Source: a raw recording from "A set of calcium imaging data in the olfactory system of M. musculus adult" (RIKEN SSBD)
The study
In vivo two-photon GCaMP imaging of sensory neurons, their axon terminals in glomeruli, and mitral/tufted cells, comparing activity during nasal airflow and during odors at several dilutions.

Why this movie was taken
One full-field recording from the odor series, in a living tracheotomized adult mouse. GCaMP3 (brighter when calcium rises) reports mitral/tufted cells, inferred to be their dendrites in glomeruli. Odor: jasmone, 1:100 inferred from the file name. Artificial sniffing, about one cycle per 0.6 s (inferred). Stimulus times are not recorded; onset at about 55 s is inferred from signal timing in sampled trials of the series; offset unknown. Both panels show the same 509 x 509 µm field. Left: fluorescence, gray. Right: dF/F against the 48-53 s mean, blurred 4 µm: black no change, red +30%, yellow +80%, white +150% or more, blue -25%, cyan -50%. 88 frames, 0.429 s apart, 3-frame running mean, covering 39.9-77.3 s of an 81 s recording. No motion or bleaching correction; detector offset not subtracted. Single sniffs cannot be resolved; flicker or banding may be aliasing.

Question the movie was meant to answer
Does mitral/tufted fluorescence change around jasmone delivery and, if so, where, when and in which direction?

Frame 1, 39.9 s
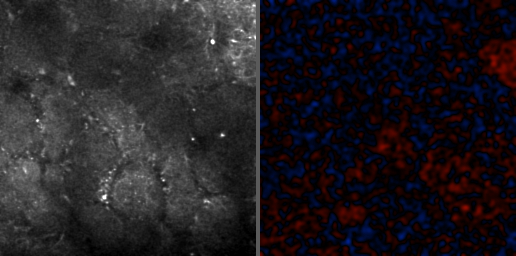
We are looking at the surface of the olfactory bulb, where mitral and tufted cells send apical dendrites into glomeruli. Each glomerulus collects axons from sensory neurons that express one odorant receptor type. Those axons release glutamate onto the tufts, while periglomerular and short-axon cells inhibit both the axon terminals and the tufts, so an odor can raise calcium in some glomeruli and lower it in others. The GCaMP3 tufts probably form the faint rounded domains, roughly 100 µm across, separated by darker borders; the clearest lies in the lower middle of the field. The bright puncta along its rim could be labelled processes or autofluorescent material.

Artificial sniffing draws air through the nose, and airflow alone can drive sensory neurons, so the circuit is not silent before odor. Jasmone will test which glomerular outputs rise or fall from that ongoing state.

About 15 s before the inferred onset, most of the field shows only weak, mixed-sign speckle, consistent with noise. A compact domain at the right edge, and fainter patches in the center and lower right, sit modestly above their 48-53 s level. Their tufts were probably more active now, through spontaneous or airflow-driven input. Slow drift in focus could contribute, but uniform bleaching would not pick out single domains.

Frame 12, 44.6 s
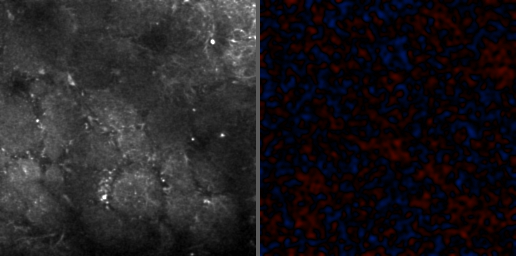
The glomerular tufts are still fluctuating around their resting level, with no sustained change, as expected about 10 s before the inferred jasmone onset. The domain at the right edge comes and goes about every 1.5 s, peaking near 41.2, 42.5 and 44.2 s at only 5-8% above reference. The central domain keeps its small elevation until about 41.6 s, loses it while the right-edge one still pulses, and is weakly raised again now. The lower-right tufts dip briefly near 42.5 s, and the domain up and to the right of the clear round glomerulus rises by about 7% at 43.8-44.2 s.

A 0.6 s sniff cycle sampled every 0.43 s would appear as just such a 1.5 s beat, so the right-edge tufts are probably driven by each puff of air. The round glomerulus and quiet tissue show no such beat, which argues against movement or a shared brightness change. In awake mice, airflow likewise helps set a different basal activity in each glomerulus (PMC13116878). The other domains are not in step and probably have their own mix of airflow input, spontaneous firing and local inhibition. An odor response will have to be larger or longer than these fluctuations.

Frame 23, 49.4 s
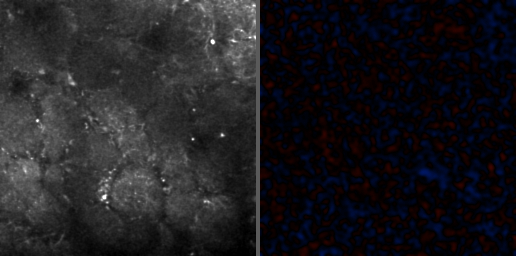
The mitral/tufted tufts are still in their ongoing, pre-odor state, with weak local rises and falls and no sustained response. The central and right-edge domains stay modestly raised at 45.5 s, joined by a patch near the upper right, but all three have faded by 46.3 s. A small spot on the border between the clear round glomerulus and its neighbor to the right then brightens at 46.3-46.8 s. It could be a brief calcium rise in one labelled process, or a bright punctum shifting slightly. The neighboring domain itself is weakly raised at 47.6 s and slightly below reference at 48.5 and 49.4 s, probably as its ongoing input wanes, although small movement or aliased sniffing could also contribute.

The quieter map from about 48 s should not be read as the circuit settling, because these frames help define the reference and so their deviations are partly averaged away.

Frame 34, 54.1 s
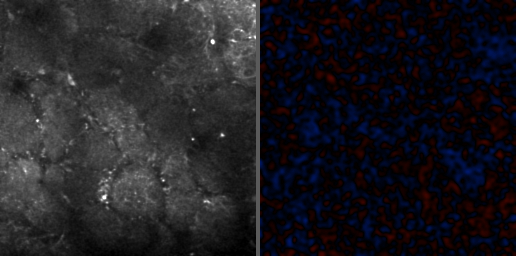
The mitral/tufted tufts are still in their ongoing pre-odor state, with one glomerulus producing another brief calcium rise. It is the domain up and to the right of the clear round glomerulus, which was slightly below reference at 49.4 s. Its fluorescence rises by about 7-8% at 51.9-52.4 s and has gone by 53.2 s. A rise of much the same size came from it near 44.2 s, so this glomerulus fires in irregular bursts. Spontaneous sensory or tuft firing probably drives them. The running mean spreads a brief event over neighboring frames, so its true duration is uncertain.

Its neighbors are not in step. The domain just above the round glomerulus is weakly raised at 50.2 and 52.8-53.7 s, while the right-edge tufts keep beating, about 4% up at 50.2 s and 4% low at 52.8 and 54.1 s. Tissue just right of the transient is also low by about 4% at 53.2-54.1 s. Local inhibition is possible, but these dips are near noise, and the transient itself slightly raises the reference in its own domain.

No sustained, jasmone-like response has appeared by 54.1 s.

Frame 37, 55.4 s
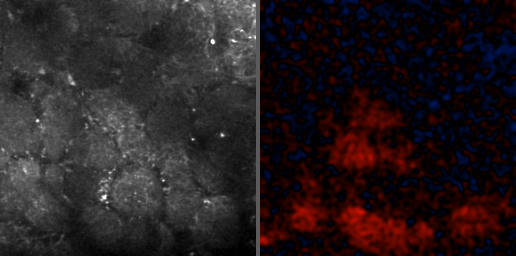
Several glomeruli have now switched on almost together, the first change well beyond the ongoing fluctuations and probably the start of the jasmone response. At 54.9 s their mitral/tufted tufts were still at baseline. By 55.4 s fluorescence is up by about 18% in the left end of the group just below the clear round glomerulus, by 13% in the domain upper left of it, and by 5-10% in the domains above it and in others at the lower left and lower right. Because each frame averages three scans, the first responding scan counts for only a third here, so the true rise is probably larger, and its exact start is uncertain by about a frame.

Jasmone probably activates the receptors feeding these glomeruli, whose sensory axons release glutamate onto the tufts and let calcium in. The round glomerulus, though surrounded by responders, barely changes, and the upper field stays near baseline. That patchiness, with puncta holding position, argues against movement or a global brightness shift. Weak dips at the upper right match earlier fluctuations, so suppression is not established.

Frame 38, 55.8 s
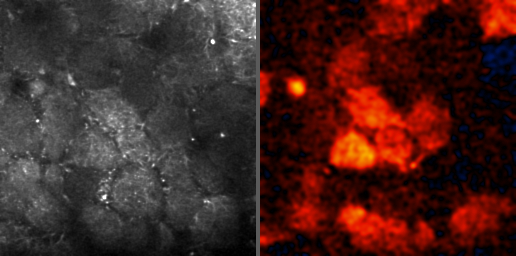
The jasmone response is strengthening and recruiting more glomeruli, as expected if receptors of differing sensitivity drive separate sets of mitral/tufted cells. In under half a second, GCaMP3 rises to about 50% above reference in the tufts just upper left of the round glomerulus and to 30-35% in the domains above it. In the lower group, the left end doubles to about 40% while the rest reaches only about 20%. The neighbor farther right, at baseline at 55.4 s, now joins at about 20%, as do tufts at the top and, at about 30%, in the upper-right corner. A compact body at the upper left, about 25 µm across, brightens by about 60%; it could be a tufted-cell soma or a small glomerulus.

The round glomerulus still barely responds, so the drive remains selective. Below the active corner, the tufts are only about 4% low, within the range of their earlier beating, so no suppression can be claimed there yet.

The upper field's apparent delay at 55.4 s may partly reflect top-to-bottom scanning.

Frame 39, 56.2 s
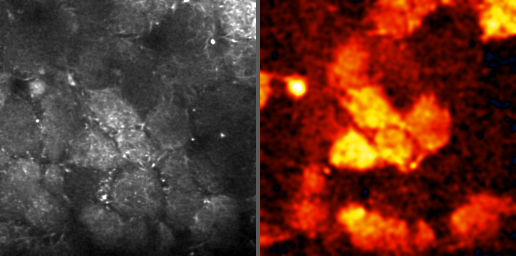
The mitral/tufted tufts are still gaining calcium across the responding glomeruli, so jasmone's excitatory drive continues to build. GCaMP3 reaches about 85% above reference in the strongest cluster domain, upper left of the round glomerulus, and about 65% in the domains just above it. The upper-right corner jumps from 30% to over 70%. The right-hand neighbor reaches about 43%, and a weaker glomerulus farther up and left doubles to about 40%. The three-frame mean turns a sudden step into such a ramp, so part of this climb is smoothing.

The right-hand neighbor was still at zero at 55.4 s, when domains on the same scan rows had begun to rise, so scanning cannot explain its lag. Weaker or slower receptor activation probably does, although the lag is under half a second and a small early rise could have been lost in noise. Dark seams still separate adjacent responders, and the round glomerulus rises only about 10%, as expected if each receives its own receptor input.

The tufts below the upper-right corner are back at baseline, so their earlier small dip was part of the ongoing fluctuation rather than an odor-driven suppression.

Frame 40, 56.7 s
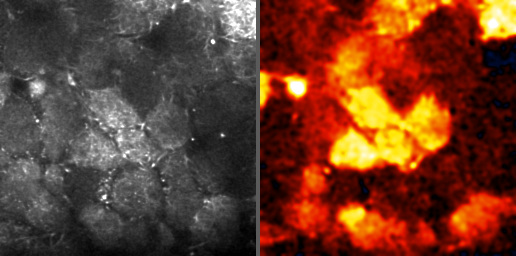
The responding glomeruli are now diverging: most mitral/tufted tufts are still gaining calcium, while a few have stopped or begun to fall. The right-hand neighbor catches up, from about 43% to 66% above reference, the weaker glomerulus farther up and left approaches 60%, and tufts just to its right reach about 30%. The earliest strong cluster domain climbs from about 85% to just over 100%, a smaller step than the one before, so its rise is slowing. The upper-right corner also passes 100%, and the compact upper-left body reaches the top of the display at 150%.

Below the still-quiet round glomerulus, the right part of the lower group slips from about 33% to 29%, although its left end climbs further, to more than 80%. A fall beside continuing rises argues against a field-wide brightness change. Local inhibition or sensory adaptation may be curbing those tufts, but aliased sniffing could also contribute.

The tufts below the upper-right corner stay within about 2% of baseline, so suppression there is still not established.

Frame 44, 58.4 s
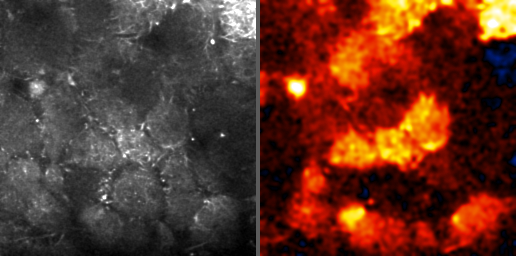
The glomeruli are leaving the jasmone response at different rates, and one has almost switched off while its neighbors stay active. In the elongated domain on the upper side of the cluster, mitral/tufted calcium peaked near 87% at 56.7 s, is about 73% above reference at 57.1 s, falls to 53% at 57.5 s and is only about 16% up by 58.4 s. A small domain at the left edge also drops, from about 80% to under 30%. A fall this fast, close to the 1-5 per second decay described for such indicators (PMC4630588), suggests that calcium entry largely stopped.

The right-hand neighbor holds near 65% until about 58 s, then eases to about 54%. The strongest cluster domain drops from just over 100% to about 60%, still well excited, while the domain beside it stays near 70%. The compact body and upper-right tufts stay high. Odor removal alone would not readily explain such selectivity; sensory adaptation or local inhibition within particular glomeruli is more likely.

The tufts below the upper-right corner are now about 5% low, possibly the start of a decrease but still close to their earlier fluctuations.

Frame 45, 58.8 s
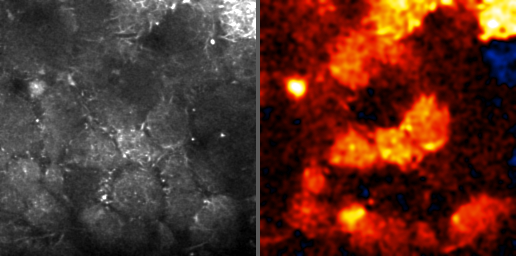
The elongated glomerulus above the cluster has now all but lost its jasmone response, while the tufts around it remain excited. Its mitral/tufted calcium, still about 16% above reference at 58.4 s, is within about 4% of baseline by 58.8 s, so a signal of more than 70% has vanished in roughly 1.7 s. The few specks below reference are no larger than noise, so there is no clear undershoot; inhibition may have ended the response, but has not visibly pushed these tufts below rest.

The glomerulus farther up and left eases from about 53% to 46%, and each of the bright trio in the cluster slips by 8-9 points. Their slower fall probably reflects sensory input that persists while adapting. The compact body stays near 140%, just below the display limit.

The tufts below the upper-right corner are now about 7-9% low, more continuously than before and beyond their earlier beating. Lateral inhibition recruited by that bright corner could begin this way, although movement beside it remains possible.

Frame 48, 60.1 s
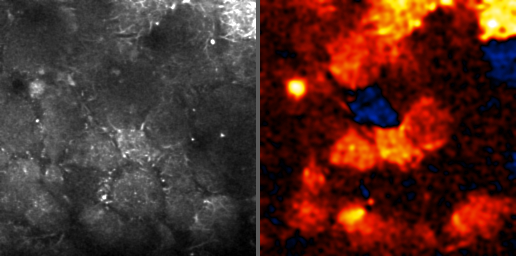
The elongated glomerulus has swung from excitation to suppression. Its mitral/tufted calcium reaches baseline by 59.2 s, is about 4% below rest across the domain by 59.7 s, and averages 7% below by 60.1 s, up to about 15% in its deepest part. The sharp glomerular outline, beside tufts that remain excited, argues against movement or bleaching.

A fall below rest implies that these tufts had ongoing calcium to lose, probably from airflow-driven or spontaneous firing. Periglomerular inhibition, recruited by the glomerulus itself or its active neighbors, could be silencing them; sensory neurons left less responsive to airflow by strong activation are an alternative.

The right-hand neighbor now drops too, from about 46% at 58.8 s to 22%, mostly after 59.2 s, while the two domains beside it lose only about 7 points. Its excitation is probably ending later, again glomerulus by glomerulus. The decrease below the upper-right corner persists at about 8-10%.

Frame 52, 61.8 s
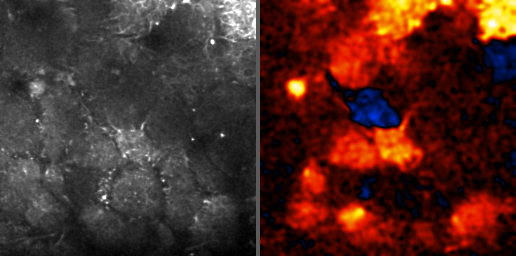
The right-hand neighbor is now ending its jasmone response, the second glomerulus in this cluster to switch off while others stay excited. Its mitral/tufted calcium falls steadily from about 22% above reference to 7% by 61.8 s, with no undershoot yet. Its sensory drive has probably adapted or been inhibited; odor removal alone would not spare the adjoining domain, which still holds at about 50-60%.

As the tuft fades, a thin process along its left edge stays raised at about 30%. It joins the still-active domain and matches a bright strand in the fluorescence, so it is probably a dendrite of that domain's cells passing the neighbor. A streak on the lower rim outlasts the interior briefly, then also fades.

The elongated glomerulus deepens slightly to about 9% below rest, so its suppression is sustained rather than a brief rebound. The decrease below the upper-right corner also persists, at about 6%. Weak dips around the round glomerulus remain near noise.

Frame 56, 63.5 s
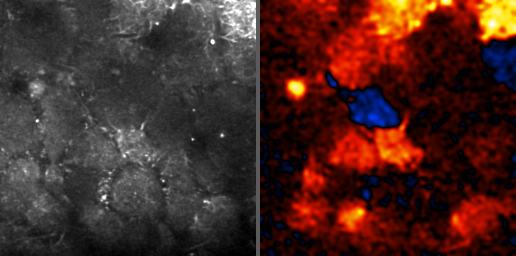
Jasmone responses have entered a slow phase: the right-hand neighbor finishes switching off, while most other responders remain excited but ease down. Its mitral/tufted calcium slips from about 7% above reference to 5% by 62.7 s and stays within a few percent of baseline, with only noise-sized dips below. Unlike the elongated glomerulus, it shows no undershoot so far, so ending excitation and falling below rest are separable; the two probably differ in local inhibition or in ongoing input available to lose.

The elongated glomerulus deepens slowly from about 9% to 11% below rest. A thin extension at its upper-left end now drops below reference too, by about 6%, perhaps a dendrite or cell body following the tuft into suppression with a delay. In the cluster, the left domain and the one beside it each decline by 5-8 points, and the lower-left tufts weaken slightly, as gradual sensory adaptation could explain.

The decrease below the upper-right corner moves between about 5% and 10%, with the same 1.5 s beat these tufts showed before odor, so airflow probably still drives them around a lowered average.

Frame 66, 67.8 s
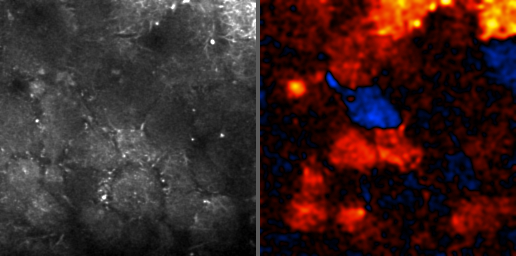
The jasmone response holds a slowly falling plateau for about 3.5 s, then several excited glomeruli weaken together between 67.4 and 67.8 s. Mitral/tufted calcium in the cluster's stronger domain falls from about 36% to 24% above reference. The compact upper-left body loses more than a quarter of its signal, and the weaker glomerulus nearby, the upper-right corner and the lower-right tufts also drop. Unlike the earlier staggered declines, this shared timing suggests that a common drive is weakening, perhaps because jasmone is being withdrawn, although its offset is unrecorded.

The cluster's left domain and lower-left tufts lose only 4-5 points, so uniform dimming cannot explain everything. Even so, weak dips spread through the quiet tissue on the right, so a small focus or brightness shift may contribute. The thin process fades with the stronger domain, supporting the idea that it is that domain's dendrite.

The elongated glomerulus is about 13% below rest, and its extension about 15%. Its small 1.5 s beat, present before odor and probably an alias of sniffing, has shrunk to about a quarter, which suggests that its tufts have lost most of their airflow-driven input. The right-edge tufts below the corner, about 9% low, still keep more than half of theirs.

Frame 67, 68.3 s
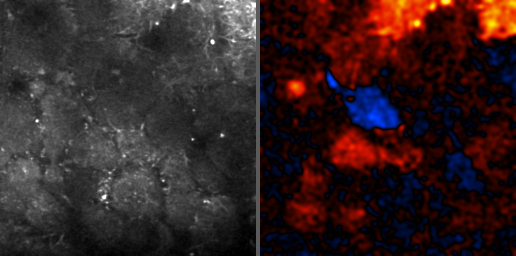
The jasmone response is now shutting down across much of the field, probably because sensory input is falling as odor leaves, although its offset is unrecorded. In under half a second, mitral/tufted calcium in the cluster's right-hand active domain drops from about 24% to 8% above reference. The lower-left tufts, those below the round glomerulus and those at the lower right lose half or more of their signal. The cluster's left domain only eases from about 26% to 23%, so its drive is more persistent.

The bright corner falls from about 59% to 50% and the top tufts by less, so the upper field is following more slowly. The decrease below the corner shrinks from about 9% to 2%, within reach of its 1.5 s beat, so it is too early to say that suppression is lifting. A shallow dip right of the cluster becomes more coherent, but remains near noise.

The elongated glomerulus sinks a little further, to about 15% below rest, so its suppression does not ease with its neighbors' fading excitation; slow inhibition or fatigued sensory axons could sustain it.

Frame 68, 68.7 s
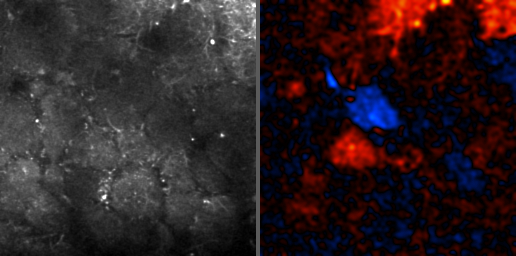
The jasmone shutdown now takes its largest step in the upper field, so excitatory drive is falling across nearly all responding glomeruli, most likely because odor is leaving the nose. Within one frame, mitral/tufted calcium drops from about 50% to 29% above reference in the upper-right corner tufts and from 41% to 30% in the top tufts, and the compact upper-left body loses about half its signal. The corner had begun to ease at 67.8 s, so it joined the shared decline but falls fastest one frame after the lower field. That short lag may come from top-to-bottom scanning, as at onset, so it need not be biological.

The cluster's left domain still holds near 23%, while the domain beside it shrinks to a weak rim around an interior at baseline. Residual receptor activation probably sustains the left tufts, and their stability argues against uniform dimming.

The elongated glomerulus reaches about 16% below rest and its extension about 22%, so suppression persists as excitation collapses around it. That favors a slow local cause, such as fatigued sensory axons or lasting inhibition, over inhibition that follows its neighbors moment by moment.

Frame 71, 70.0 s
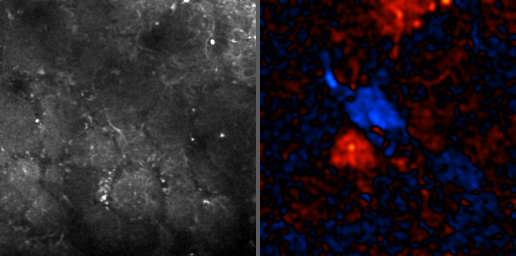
The upper-right glomerulus is now completing its shutdown, leaving a few tufts with lingering excitation. Its mitral/tufted calcium falls from about 29% above reference to 17% by 69.1 s and 4% by 70.0 s, a steady decline compatible with excitatory input ending and GCaMP3 clearing. The top tufts relax more slowly, from about 30% to 17%, along with the thin process descending from them, probably a dendrite. The compact upper-left body nears baseline.

Two glomeruli begin to change sign. The cluster's middle domain, excited a few seconds ago, is now 3-4% below rest inside a weakly raised rim, while the right-hand neighbor, silent since about 62.7 s, climbs to about 5% above reference, well beyond its pre-odor noise.

The decrease below the upper-right corner persists at about 5% until 69.6 s and is patchy by 70.0 s. Lateral inhibition recruited by that corner could fade this way, but its 1.5 s beat blurs the timing, and movement remains possible.

The cluster's left domain still holds near 24%. The elongated glomerulus deepens slightly to about 17% below rest, so its suppression has not recovered with the loss of excitation elsewhere.

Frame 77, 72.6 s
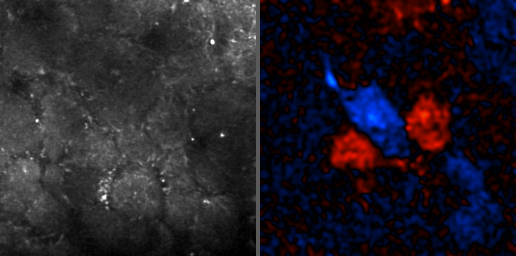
The right-hand neighbor now switches on for a second time while most of the field is quiet, probably a late or offset response. Its mitral/tufted calcium climbs steadily from about 5% above reference at 70.0 s to 18% by 72.6 s, within the outline of its first response. Release from inhibition, or recovery of sensory drive as jasmone concentration falls, could explain this slow rebound. Spontaneous activity is unlikely, because two other jasmone recordings of this field show the same rise at the same time.

The elongated glomerulus sits about 19% below rest, and the cluster's middle domain just below it has joined it, at about 9% below, so a second glomerulus has gone from excitation to suppression. A bright strand on the border between them, raised while that domain was active, returns to its resting brightness by 72.6 s, so it is probably one of its dendrites losing calcium.

The left domain holds at about 20%, and the top tufts fade to 8%. Shallow decreases of 5-7% spread through the lower right and upper-right corner, perhaps post-response undershoot, although slow focus drift could contribute; it would not produce the new rise's sharp glomerular outline.

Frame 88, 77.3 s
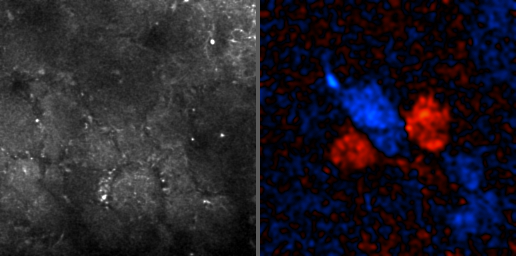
The olfactory bulb has settled into a lasting, mixed after-state, with excited and suppressed glomeruli side by side. The right-hand neighbor's late response gains only slightly, to about 23% above reference by 74-75 s, then holds near 20%. A rise sustained for nearly 5 s makes a brief spontaneous burst unlikely; recovering sensory drive, lingering jasmone or release from inhibition remain possible. The elongated glomerulus stays about 18-19% below rest and its extension nearly 30%, showing no recovery some 17 s after suppression began, while the middle domain stays 8-10% below. A slow process such as fatigued sensory axons is plausible, though lasting inhibition is not excluded.

The left domain holds near 24% until about 76 s, then slips to 18%, still rippling with the 1.5 s beat expected of aliased sniffing. The late-responding neighbor lacks a clear beat, so its drive is probably more continuous. The top tufts return to near baseline as residual excitation drains away. Shallow lower-right decreases persist, and slow focus drift could contribute.

Mitral/tufted fluorescence thus changes in both directions around the inferred odor period: fast, selective excitation, glomerulus-specific decay, then suppression and a late rise that outlast the main response.

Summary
Each glomerulus gathers sensory axons of one receptor type, whose glutamate excites mitral/tufted tufts while local interneurons restrain them; GCaMP3 reports the resulting tuft calcium. From 39.9 to 54.9 s the tufts fluctuated by less than about 10%. The right-edge tufts beat every 1.5 s, as sniff-driven activity would when sampled this slowly; other domains fired in irregular bursts. At 55.4 s many glomeruli switched on almost together, then strengthened and recruited others. The strongest domains reached about 100% or more above reference by 57 s, while the round glomerulus barely responded.

Responses then diverged. The elongated glomerulus was near baseline by 58.8 s and suppressed from about 60 s to the end, deepening from 7% to 19% below rest. Its right-hand neighbor faded by 62.7 s. Most other responders held until a shared decline at 67.4-70 s, probably as odor left. The cluster's middle domain then fell 8-10% below rest, and the right-hand neighbor rose a second time, to about 20%.

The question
Largely answered. Mitral/tufted fluorescence clearly changes, in both directions. Excitation starts at 55.4 s and spreads across the cluster, top, upper-right corner and lower field (55.8, 58.8 s). The elongated glomerulus falls below rest by 60.1 s and stays there (68.3, 77.3 s). A shallow decrease of about 7% settles in below the upper-right corner from about 58.8 s, and a late rise appears at 70-77.3 s. Sharp glomerular borders and opposite signs side by side argue against bleaching or global drift. Two other jasmone recordings of this field repeat the onset, the shared decline, the suppression and the late rise at the same times, so these are locked to the stimulus sequence. Attribution to jasmone itself is still inferred: stimulus times are unrecorded and there is no odor-free comparison. The raw detector offset probably makes the percentages underestimates.

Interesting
1. Excitation turns into suppression lasting at least 17 s in the elongated glomerulus. Its small sniff-rate beat falls to about a quarter or less at the same time, in all three recordings, while the right-edge tufts keep most of theirs. That points to lost airflow-driven input, either because its sensory axons stopped responding or because inhibition blocks them. In other work, habituation after 30 s of odor was traced to the sensory neurons rather than the bulb (PMC4585128). The change is near certain, its cause unknown. Imaging axon terminals and tufts together, with airflow paused or GABA receptors blocked, would separate these.

2. The right-hand neighbor goes silent by 62.7 s, then rises again from 70 s as others shut down. High odor concentration may block its sensory axons' firing, which recovers as odor clears; isolated sensory neurons can lose spikes when strongly depolarized (PMC7198493). Release from inhibition is the alternative. The two phases are near certain, since they repeat in all three recordings. Varying concentration and duration while imaging the terminals would test this.

3. The right-edge tufts, which beat with the probable sniff rhythm before odor, sit about 7% lower while the corner beside them is excited, yet keep beating. Lateral inhibition may be trimming rather than silencing their airflow-driven activity. In anesthetized mice, strong lateral inhibition comes from only a few surrounding glomeruli (PMC6367436), so a specific link from the corner is plausible. Confidence is moderate, because the change is small and movement remains possible. Repeated trials with motion correction, then silencing the corner glomerulus or local interneurons, would test it.

